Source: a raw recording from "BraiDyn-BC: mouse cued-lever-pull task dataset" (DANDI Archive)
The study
A collection pairing wide-field calcium imaging of mouse cortex with behaviour in 25 mice over 15 sessions of learning to pull a lever for water after a tone. The same mice were also imaged at rest and, later, anaesthetised with sensory stimuli.

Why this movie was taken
It is one resting-state recording, after training day 15, not chosen for what it shows. The head-fixed male (VG1-GC#63, VGluT1-Cre::Ai162, 194 days old) is awake and satiated; no tones or rewards, lever free to pull. GCaMP6s in excitatory neurons reports population activity, seen through intact skull. Olfactory bulbs at top, visual cortex at bottom, left hemisphere on the left. Left panel: blue-excited fluorescence, fixed contrast. Right panel: blue minus violet dF/F (violet is the calcium-insensitive reference) against each pixel's 25th percentile in the clip, -4.3% black to +33.5% white; some blood-flow signal may remain on vessels. 199 frames, 0 to 59.4 s, about 0.3 s each (9 raw frames averaged, so faster changes are blurred). No scale given. Lever pulls: 2.9, 7.4, 17.5-17.7, 19.1, 29.8-30.0, 32.8-33.9, 38.8-39.0, 41.5-44.7, 45.1, 45.5, 46.0, 47.1, 51.7 s; no licks. Load-sensor body movement is highest at 30-36 s.

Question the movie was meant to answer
How does activity across dorsal cortex vary at rest, and does it relate to spontaneous movement and lever pulls?

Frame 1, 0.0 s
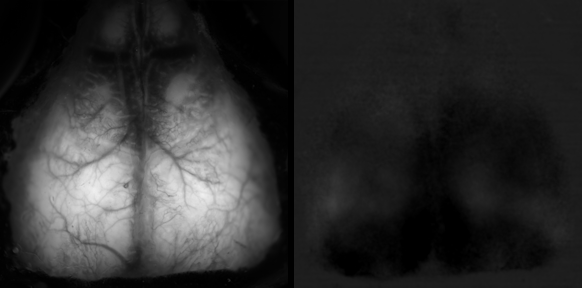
The dorsal cortex of an awake, satiated mouse starts the clip in a quiet state, with excitatory population activity at or below its own low baseline almost everywhere. Two mirror-image hemispheres lie behind the olfactory bulbs, divided by the midline sinus. From front to back they carry frontal and motor areas, somatosensory cortex with its lateral whisker region, retrosplenial cortex along the midline, and visual cortex. When glutamatergic neurons fire, calcium enters and GCaMP6s brightens, so each point sums many cell bodies, dendrites and axons. The sensor decays over roughly a second, so it smooths the spiking. The raw fluorescence mostly maps expression, illumination and absorbing vessels; dF/F reports the change in activity.

In the dF/F map, retrosplenial and visual cortex sit lowest on both sides, below the 25th-percentile reference, while faint patches in lateral somatosensory and parietal cortex stand only slightly higher. This bilateral similarity fits shared drive through callosal and thalamic connections and arousal systems, although one frame cannot separate these, or exclude a residual blood-volume contribution.

The first lever pull comes at 2.9 s. The recording asks whether activity rises from this quiet state on its own or with movement, and whether it does so locally or across the whole cortex.

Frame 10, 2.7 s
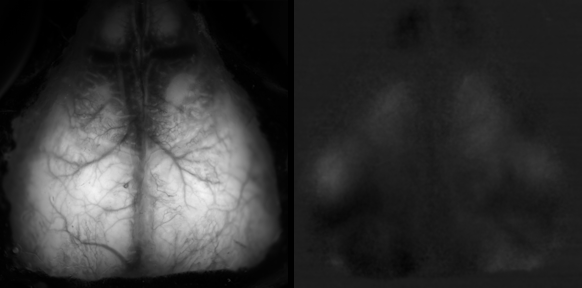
Excitatory activity rises out of the quiet state within about 0.6 s, well before the first recorded pull, and moves through distinct cortical networks rather than lifting the whole cortex at once. Visual cortex rises first on the left and frontal-motor cortex on both sides. By 0.9 s visual cortex is active bilaterally. At 1.8 s the frontal signal has weakened while retrosplenial and visual cortex are raised, and a mirror-image central zone, probably limb and trunk somatosensory cortex, stays low. Most of this collapses by 2.4 s, with a remnant in right visual cortex.

A different pattern then appears at 2.7 s: frontal-motor cortex together with lateral somatosensory cortex, probably the whisker region, strongest on the left. Its timing fits preparation or the start of the 2.9 s pull, or accompanying whisking, but frame averaging may blur the two. The largely bilateral, modest rises fit callosal and thalamocortical coupling. Their fast reversal favours neural activity over slower blood-volume change.

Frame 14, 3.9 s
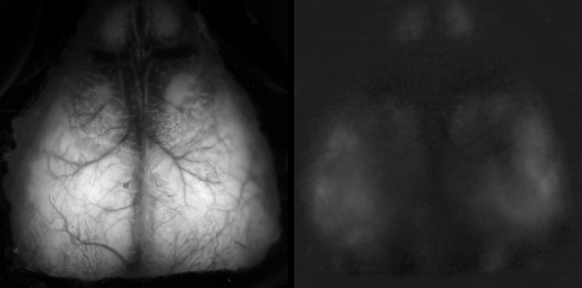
The first pull at 2.9 s coincides with a brief, almost cortex-wide burst of excitatory activity. By 3.0 s, frontal-motor and lateral somatosensory cortex are strongly active on both sides, most on the right, where both exceed 20% dF/F. Retrosplenial cortex rises less, and visual cortex and a mirror-image zone beside retrosplenial cortex, probably trunk somatosensory or parietal cortex, rise least, by about 7-10%. The burst recruits the regions already faintly raised at 2.7 s, so that pattern was probably its leading edge, although the stronger side switches. Motor command, limb and whisker feedback, and arousal could all contribute, and 0.3 s averaging cannot order them.

The burst peaks later behind than in front: at 3.3 s frontal-motor cortex is already falling while posterolateral, central and visual cortex still climb. By 3.9 s frontal activity is nearly gone, leaving lateral somatosensory and adjoining posterior cortex raised. Sequential spread or continued sensory feedback could explain this lag, while GCaMP6s decay smooths the decline. The olfactory bulbs rise clearly at 3.3 s and outlast the frontal burst, perhaps through sniffing. Vessel-edged texture at the peak suggests slight brain movement adds some signal, but not the regional pattern.

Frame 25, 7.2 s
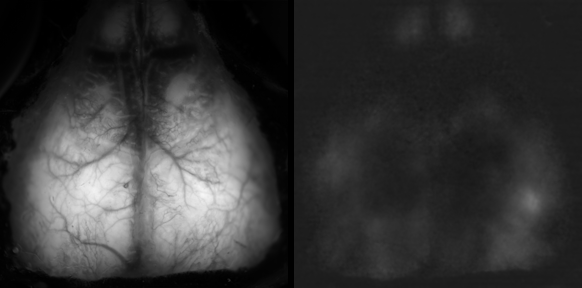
Excitatory activity drops almost cortex-wide after the burst, then returns as small, shifting patches with no pull recorded. By 4.5 s frontal-motor, retrosplenial and visual cortex lie well below baseline on both sides, and right lateral somatosensory cortex is lowered least. This is probably a brief shared pause in firing, from reduced thalamic or arousal drive or recurrent inhibition. A blood-volume rise after the burst could deepen it, but the recovery by 5.1 s is fast for blood flow alone.

Visual cortex recovers first, more strongly on the left. A right lateral somatosensory band follows at 5.4 s, then bilateral central somatosensory cortex at 6.0 s and right visual cortex at 6.6 s. The hemispheres are therefore only loosely coupled here.

At 7.2 s, just before the 7.4 s pull, lateral somatosensory cortex is raised on both sides, with a focus on the right near its border with lateral visual areas. The olfactory bulbs, low at 5.1-6.0 s, rise too, perhaps with renewed whisking and sniffing. Frontal-motor cortex is barely raised.

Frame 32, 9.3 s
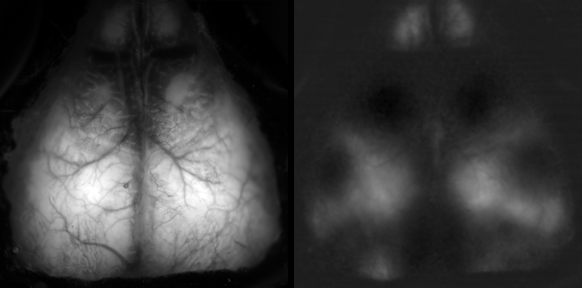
The second pull, at 7.4 s, coincides with another near-cortex-wide burst, supporting a link between these bursts and movement, though 0.3 s averaging cannot show which leads. By 7.5 s, frontal-motor, lateral somatosensory and visual cortex are strongly active on both sides, while central somatosensory-parietal cortex rises least, as at the first pull. Sharp vessel edges suggest slight brain motion adds some signal.

The pattern then inverts. By 8.4 s this central zone has risen further and is among the most active cortex, joined by a band running laterally, probably along the border between somatosensory and visual areas. This is therefore delayed recruitment, not just slow GCaMP6s decay, and perhaps reflects limb and trunk feedback or parietal processing as posture settles. It fades only slowly to 9.3 s, while frontal-motor cortex falls below baseline and the probable whisker region and retrosplenial cortex become low. Local inhibition or withdrawn drive could explain this, with some blood-volume contribution. The olfactory bulbs again lag, peaking near 9.0 s.

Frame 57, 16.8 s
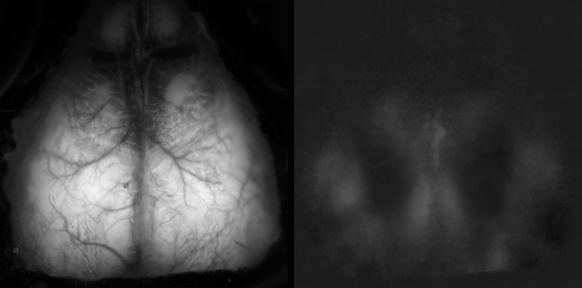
Excitatory cortex produces another strong burst, this time with no lever pull recorded, so a pull is not required for these events. At 10.5 s most somatosensory and visual cortex has dropped to or below baseline, while anterolateral frontal cortex is already faintly raised on both sides. By 11.7 s frontal-motor cortex and a continuous lateral somatosensory arc are strongly active, above 20% in front, reaching farther back on the right, while central somatosensory-parietal cortex rises only to 5-8%. The load sensor averages little body movement then, but sharp vessel edges suggest slight brain motion, so a face or whisker movement is possible; so is a purely internal burst.

By 12.6-12.9 s frontal, lateral and visual cortex lie below baseline, which fits inhibition or withdrawn drive, perhaps with added blood volume. The olfactory bulbs are not raised.

Smaller networks then take turns. Retrosplenial, visual and left lateral somatosensory cortex rise together at 13.8 s, and frontal, lateral and retrosplenial cortex at 15.0 s while visual cortex is depressed. Retrosplenial and left visual cortex lead at 16.2 s. This alternation fits switching between coupled networks. By 16.8 s activity favours retrosplenial and left lateral somatosensory cortex, with frontal-motor cortex only faintly raised before the 17.5 s pull.

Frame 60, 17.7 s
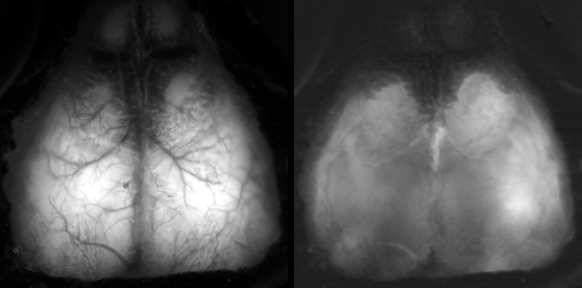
The third pull, at 17.5-17.7 s, coincides with another near-cortex-wide excitatory burst, which starts abruptly rather than building up. At 17.1 s retrosplenial and left lateral somatosensory activity persists only weakly and frontal-motor cortex is fading, so no preparatory ramp is visible. By 17.4 s frontal-motor and lateral somatosensory cortex rise together on both sides, while central somatosensory-parietal cortex stays low. By 17.7 s this central zone has risen too, though it remains weaker than the frontal and lateral areas. Its roughly one-frame delay fits intracortical spread or limb and trunk feedback.

The strongest focus is in right posterolateral somatosensory cortex, probably the posterior whisker field, although the left side was favoured beforehand. The pre-pull pattern therefore did not predict the dominant side. Stronger left-sided whisker or body input could explain the asymmetry, but cannot be confirmed here. The bright midline streak follows the sinus and predates the burst, so it probably includes vascular signal.

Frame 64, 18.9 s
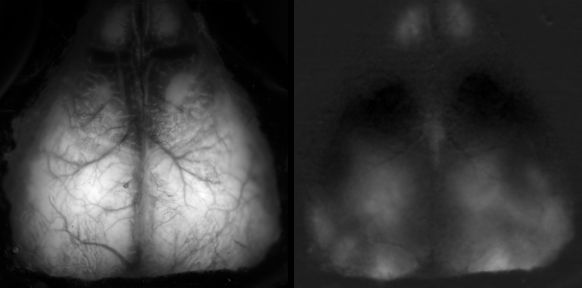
Excitatory activity drains from the front of the cortex while central and posterior areas stay active, repeating the sequence after the 7.4 s pull. Frontal-motor cortex weakens at 18.0 s, is nearly quiet by 18.3 s and lies well below baseline on both sides by 18.9 s. Withdrawn drive or recurrent inhibition probably ends its firing, and a delayed blood-volume rise may deepen the trough.

Central somatosensory-parietal cortex instead strengthens by 18.0 s and then fades more slowly. On the right, a band joins it to the earlier posterolateral focus, suggesting spread between these areas or successive limb, trunk and whisker feedback. Posterior visual cortex becomes more distinct from 18.3 s and outlasts much of the burst. The olfactory bulbs again lag, rising from 18.0 s, perhaps with sniffing.

Frontal-motor cortex is still depressed just before the 19.1 s pull, so no population-wide preparatory rise is visible; small active groups could be missed. The midline streak faded within 0.3-0.6 s, making slight brain motion likelier than slow vascular signal alone.

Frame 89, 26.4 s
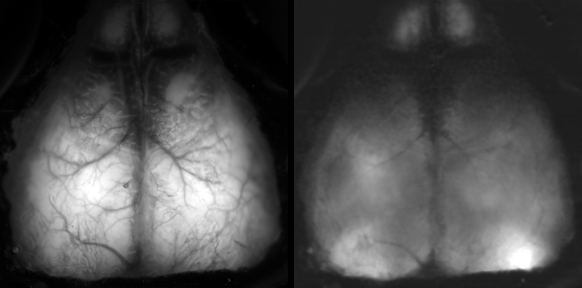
After the 19.1 s pull excitatory activity builds over about a second rather than leaping up, and it favours the back of the cortex. By 20.1 s central somatosensory-parietal cortex reaches about 18% and posterolateral cortex 22-27%, joined on the right by the same band as after the previous pull, while anterolateral frontal cortex rises only 3-4%. Body movement is high in this period, so limb and body feedback may sustain it. Activity drains by 21.3 s, left visual cortex lasting longest. After a weak frontal and lateral rise at 21.9 s, nearly all cortex lies below baseline by 22.8 s, probably from withdrawn drive or inhibition, deepened by blood volume.

Left visual cortex leads the recovery, reaching 16-18% at 23.4-23.7 s. Frontal-motor and lateral cortex follow at 24.3-24.6 s while right visual cortex is depressed, and retrosplenial strips strengthen by 25.2 s. At 26.1 s, with no pull recorded, a near-cortex-wide burst matches the mean size of that at 20.1 s. Visual cortex dominates on both sides at about 26%, and anterolateral frontal cortex joins weakly at 6%. By 26.4 s right visual cortex leads. Modest body movement, arousal, visual input or eye movement could drive it. The olfactory bulbs, low at 24.0-25.2 s, are raised again, perhaps with sniffing.

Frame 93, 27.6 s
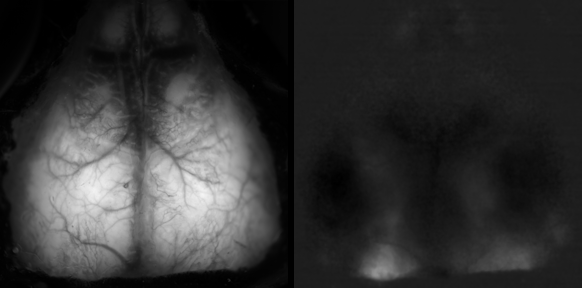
Excitatory activity drains from front to back with no pull recorded, so this sequence, seen earlier after pulls, does not need one. Frontal-motor cortex is below baseline on both sides by 26.7 s, lateral somatosensory cortex follows by 27.0 s on the left and 27.3 s on the right, and retrosplenial cortex darkens too. Central somatosensory-parietal cortex fades more gradually. Withdrawn thalamic or arousal drive, or recurrent inhibition, probably ends the firing; the staggered regional order argues against one uniform blood-volume change, though blood may deepen the troughs.

Visual cortex lasts longest, but its balance shifts: the intense right focus weakens after 26.7 s, while left activity contracts to a compact posteromedial focus that is the strongest cortical signal by 27.6 s. GCaMP6s decay explains some persistence, but this reshaping suggests continued local firing, perhaps from changing visual input, eye movement or internal dynamics. The olfactory bulbs outlast frontal cortex, then fall near baseline by 27.6 s.

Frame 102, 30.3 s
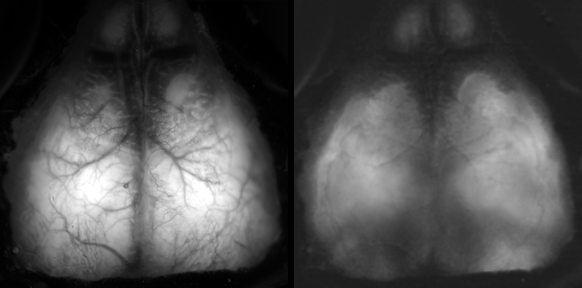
Excitatory cortex makes a small frontal event that dies out, then a near-cortex-wide burst with the 29.8-30.0 s pull. By 28.2 s frontal-motor and anterolateral somatosensory cortex have risen on both sides with no pull recorded, while the left visual focus has faded. The frontal rise is mostly gone by 28.8 s, leaving a brief patch in right lateral somatosensory cortex, followed by one on the left at 29.1 s. Possibly these reflect whisker or face movement, or an internal event too weak to recruit the rest of cortex. Right visual cortex alone stays active throughout to 29.4 s, when most other cortex is near baseline, so again no broad ramp precedes the pull.

By 30.0 s frontal-motor, lateral and central somatosensory-parietal cortex are active bilaterally, and they strengthen by 30.3 s, most on the right. Retrosplenial and most visual cortex rise least. Continuing body movement, motor output and arousal probably sustain this growth. The olfactory bulbs rise with the burst this time, with little lag. Brief bright vessel edges at 30.0 s indicate brain motion, but the regional increase outlasts them.

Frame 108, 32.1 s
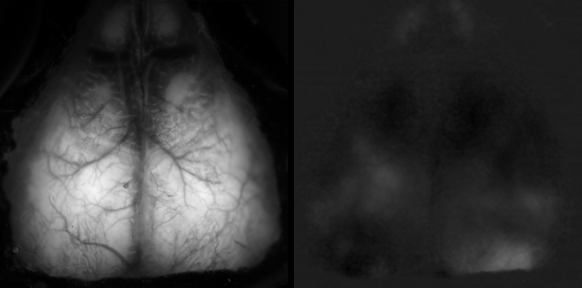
Excitatory cortex peaks at about 30.6 s, then shuts down from front to back, as after earlier bursts. Anterolateral frontal cortex reaches baseline by about 31.5 s, about as fast as GCaMP6s decay allows, so firing there probably stopped abruptly. Small mirror-image patches of medial motor cortex linger until 31.8 s, but by 32.1 s frontal-motor cortex is below baseline on both sides, from withdrawn drive or inhibition, perhaps with added blood volume.

Somatosensory activity shrinks to different remnants: a central somatosensory-parietal focus on the left, and the familiar posterolateral focus on the right. Right posterior visual cortex strengthens at 30.6 s and outlasts everything, whereas a small left visual focus disappears and left visual cortex is depressed by 32.1 s. This asymmetry argues for local or one-sided visual drive. The olfactory bulbs again outlast frontal cortex.

The trough falls within the period of strongest body movement, so movement probably does not sustain cortex-wide activity continuously, although a brief pause in movement is possible.

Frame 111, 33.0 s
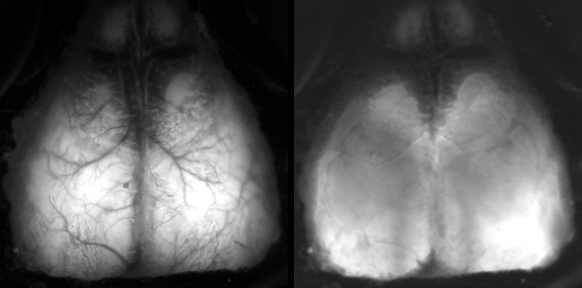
Excitatory cortex leaps from its trough into the strongest burst so far, as the 32.8-33.9 s pull begins during the period of strongest body movement. At 32.4 s the right visual and left central remnants are fading. By 32.7 s activity has risen bilaterally, led by retrosplenial, visual and right posterolateral cortex, with anterolateral frontal cortex weakest. This may precede the pull, but 0.3 s averaging could include its onset.

By 33.0 s nearly all cortex is active, averaging about 20%. Visual cortex dominates more than in any earlier pull-linked burst, reaching about 30% on both sides, and on the right it and adjoining posterolateral cortex approach the display ceiling. Central somatosensory and medial motor cortex are intermediate, and anterolateral frontal cortex rises least, by 13-15%. Movement-linked arousal probably adds to motor and sensory drive; in other mice running first depolarises primary visual cortex (PMC5883328). Left visual cortex, deeply depressed at 32.4 s, joins strongly, so its trough did not prevent rapid recruitment. The olfactory bulbs rise with the burst. Bright vessel edges and brightening beyond the cortex suggest motion or scattered light inflates its size.

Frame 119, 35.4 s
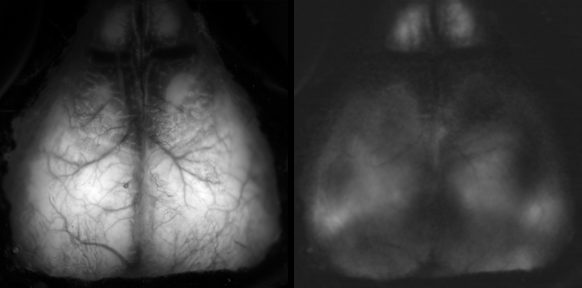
Excitatory activity shifts from the visual-dominated burst into the central and posterolateral sites that persisted after earlier pulls. At 33.3 s, the peak of the burst, the right-sided maximum has moved forward from visual to posterolateral cortex, and central somatosensory-parietal cortex is rising; the bright midline flash is probably brain motion. By 33.9 s, as the pull ends, mirror-image central zones and compact posterolateral foci stand out, while frontal-motor cortex and the probable whisker region between them have fallen.

The central zones hold 24-29% from 33.6 to 34.5 s, too flat for GCaMP6s decay alone, so firing continues after the pull, probably driven by the strong body movement recorded then. They fall by half by 35.4 s, about as fast as the sensor may decay. Retrosplenial cortex darkens early. The olfactory bulbs stay high and outlast the frontal burst, perhaps through sustained sniffing.

The paired foci lie behind the depressed whisker region, so auditory or lateral visual association cortex is possible. In other mice running depolarises limb sensorimotor and auditory cortex but hyperpolarises whisker somatosensory cortex (PMC5883328), which resembles this pattern.

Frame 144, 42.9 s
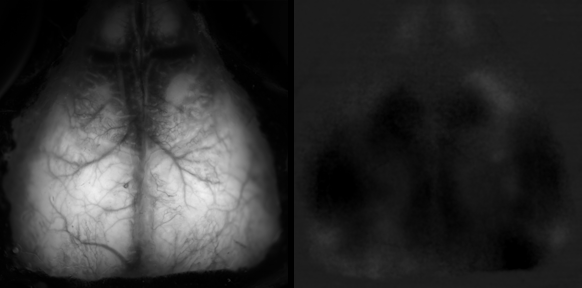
Excitatory cortex makes two more pull-linked bursts with different make-ups, then falls silent while the lever is still pulled. As the period of strong body movement ends, visual cortex drops below baseline by 36.6 s, faint central somatosensory zones reappear, and the olfactory bulbs return to baseline, perhaps as sniffing stops.

Frontal activity ramps up before the 38.8-39.0 s pull. It is faint at 37.8 s, rises to 5-6% at 38.1 s and 8-11% at 38.4 s, when lateral somatosensory cortex has joined on both sides, and exceeds 20% at 39.0 s. This fits preparation, or whisking or posture change that starts before the lever moves. Visual cortex barely joins until 39.3-39.6 s. By 40.5 s the pattern has reversed, leaving visual cortex active, mainly on the left. With the next pull, at 41.4-41.7 s, frontal, lateral and visual cortex are all active, and the central zone again rises least. Differences in arousal, visual input or movement could explain the change.

By 42.9 s, midway through the 41.5-44.7 s pull, most cortex is at or below baseline, with a fading right anterolateral frontal patch that was clearer at 42.6 s. The cortex-wide burst therefore probably marks movement onset rather than holding, although residual blood volume may deepen the trough.

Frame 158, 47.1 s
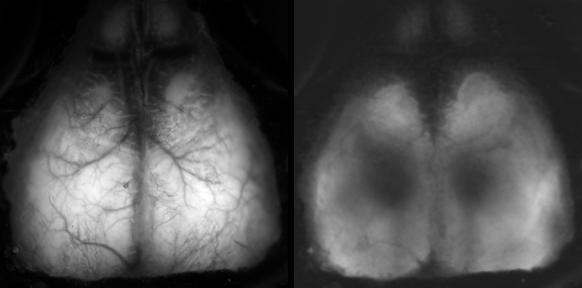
Anterolateral frontal cortex fires during the held pull, while much of the cortex behind it stays silent. Bilateral activity stronger on the right appears by 43.5 s, peaks at 44.1 s with 18% on the left and 25% on the right, and halves by 44.4 s. So the cortex-wide burst marks pull onset, but this area is also active during holding. It could support forelimb or orofacial output; no licks were recorded. A posterior lateral somatosensory band and right visual cortex stay below baseline, suggesting withdrawn drive or inhibition. At 44.7 s, as the pull ends, medial motor, retrosplenial and lateral somatosensory cortex join briefly.

By 45.0 s this has faded, the central zones are depressed and small mirror-image visual foci appear, fitting callosal or shared thalamic drive. At 45.6 s, after pulls at 45.1 and 45.5 s, mainly anterolateral frontal cortex is active, so pulling need not recruit all cortex.

At 46.2 s, just after the 46.0 s pull, frontal cortex makes its strongest burst so far, up to 28%, with lateral somatosensory cortex, while the central zones stay near baseline. With the 47.1 s pull the burst spreads, strongest in right posterolateral cortex and weakest centrally. Little body movement is recorded in this period, so these bursts do not simply follow its amount; vessel edges suggest some motion.

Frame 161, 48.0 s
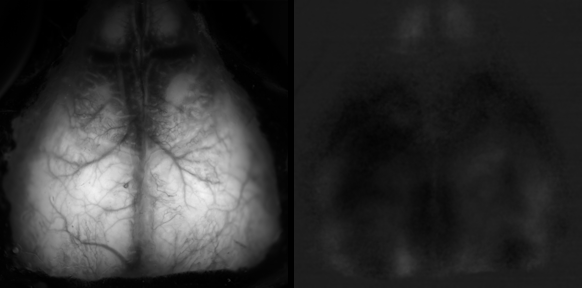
Excitatory cortex holds its burst for one more frame, then shuts down almost everywhere at once. Frontal-motor activity is slightly stronger at 47.4 s, but by 47.7 s frontal, lateral somatosensory and visual cortex have all dimmed together, and by 48.0 s most lie at or below baseline, with retrosplenial cortex among the lowest. This differs from the earlier front-to-back shutdowns and suggests loss of a shared drive, such as thalamic or arousal input, or widespread recurrent inhibition. The fall is fast for GCaMP6s, so ending brain motion or blood-volume change probably contributes.

Central somatosensory-parietal cortex shows no delayed surge, so that sequence does not follow every pull; perhaps this brief pull brought less limb or postural feedback. It was least active in the burst, yet on the right is now less depressed than its neighbours. A small left posteromedial visual focus remains, near the one seen at 27.6 s, while part of right lateral visual cortex is depressed. The olfactory bulbs again outlast the cortex.

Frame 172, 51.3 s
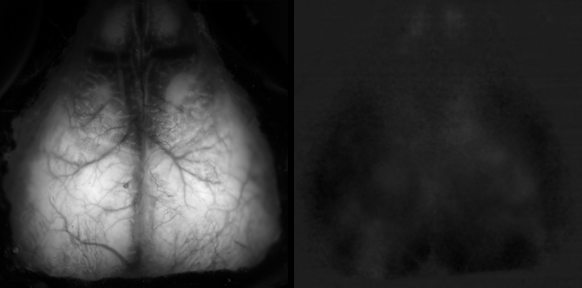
With no pull recorded, excitatory activity climbs out of the trough through a regional sequence rather than a cortex-wide burst. At 48.6 s frontal-motor, retrosplenial and right visual cortex sink further, while a left posterolateral focus and a smaller left lateral visual spot are already active; the posteromedial visual focus is gone. By 49.8 s frontal-motor and lateral cortex have risen on both sides, but visual cortex stays deeply depressed, so recovery is not a uniform return of drive or blood volume.

At 50.1 s mirror-image medial frontal, lateral and retrosplenial areas are active together around low central zones, fitting callosal or shared thalamic coupling. That symmetry then breaks: by 50.7 s anterolateral frontal and most right-sided activity has fallen, while left activity extends from posterolateral into visual cortex. This suggests a backward-spreading wave, or successive local drives, perhaps with whisking.

By 51.3 s nearly all cortex is at or below baseline, so no broad ramp precedes the 51.7 s pull.

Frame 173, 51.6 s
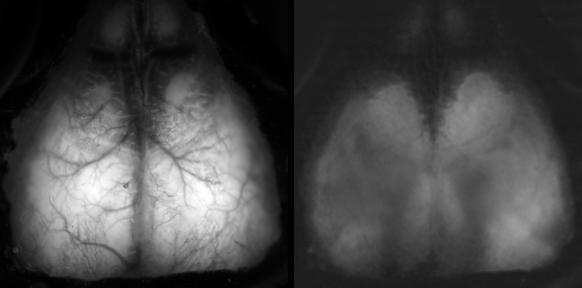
Excitatory cortex leaps from trough to near-cortex-wide burst within one frame as the 51.7 s pull begins, again without a broad ramp, although 0.3 s averaging cannot show whether firing or lever movement came first. Frontal-motor cortex rises to 10-15% on both sides together with paired retrosplenial strips. The central somatosensory-parietal zones reach only about 7-8%, and medial visual cortex rises least. Motor output, arousal and shared thalamic drive could together produce this.

The strongest focus is in right lateral visual and adjoining posterolateral cortex, although right visual cortex was among the most depressed areas at 51.3 s and the left side led at 50.7 s. So, as at 33.0 s, a deep trough does not prevent rapid recruitment, and the preceding asymmetry does not predict the dominant side. Left visual and lateral somatosensory cortex join more weakly, suggesting one-sided visual or body input on top of the shared drive. The olfactory bulbs barely change, which argues against a uniform optical brightening.

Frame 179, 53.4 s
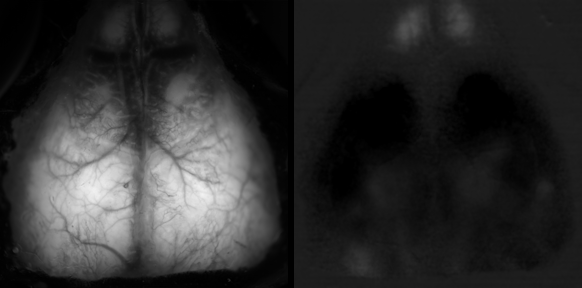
Excitatory cortex brings its burst to a peak at 51.9 s, then shuts down from front to back. At the peak nearly all cortex is active, with right lateral visual and posterolateral cortex strongest; sharp vessel edges suggest motion adds some signal. Frontal-motor cortex dims at 52.2 s, is near baseline by 52.5 s and keeps darkening to 53.4 s, joined by lateral somatosensory cortex, most on the left. Withdrawn drive or inhibition probably ends the firing, while blood volume may deepen the slow late trough.

The central somatosensory-parietal zones, weak at 51.6 s, catch up at the peak, reaching about 17%, and outlast frontal cortex on both sides, as does the right posterolateral focus. This pull was also brief, so pull duration alone does not explain the missing central phase after 47.1 s; the load sensor shows somewhat more body movement from 52 s than around 47 s, which could. By 53.4 s a compact left visual focus stands out, suggesting local firing. The olfactory bulbs again lag, rising clearly at 52.2 s and staying high, perhaps with sniffing.

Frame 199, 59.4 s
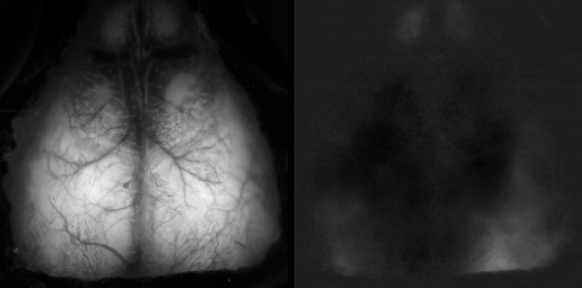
Excitatory cortex, with no further pulls and little body movement, cycles through moderate bilateral network activity instead of another near-cortex-wide burst. Frontal-motor cortex climbs out of its deep trough by 54.3 s, too fast for blood volume alone, together with lateral somatosensory arcs that are strongest on the right. Frontal cortex sinks again by 54.9 s while right lateral and visual cortex stay active. By 55.5 s the ring returns, joined by small mirror-image posterolateral visual foci, fitting callosal or shared thalamic drive. It strengthens laterally to about 10% on the right at 56.7 s, fades through 57.3 s, and returns by 58.5 s. Vessel edges stay soft, so brain motion contributes little; whisking or internal dynamics could drive these rises.

The central somatosensory-parietal zones stay at or below about 1% throughout, consistent with limb or trunk feedback driving their earlier surges. By 59.4 s frontal and central cortex are below baseline, while right visual cortex again outlasts them, more strongly than the left. The olfactory bulbs rise and fall out of step with cortex.

The clip thus ends with resting activity continuing without pulls: movement accompanies the largest bursts, but is not needed for structured regional activity.

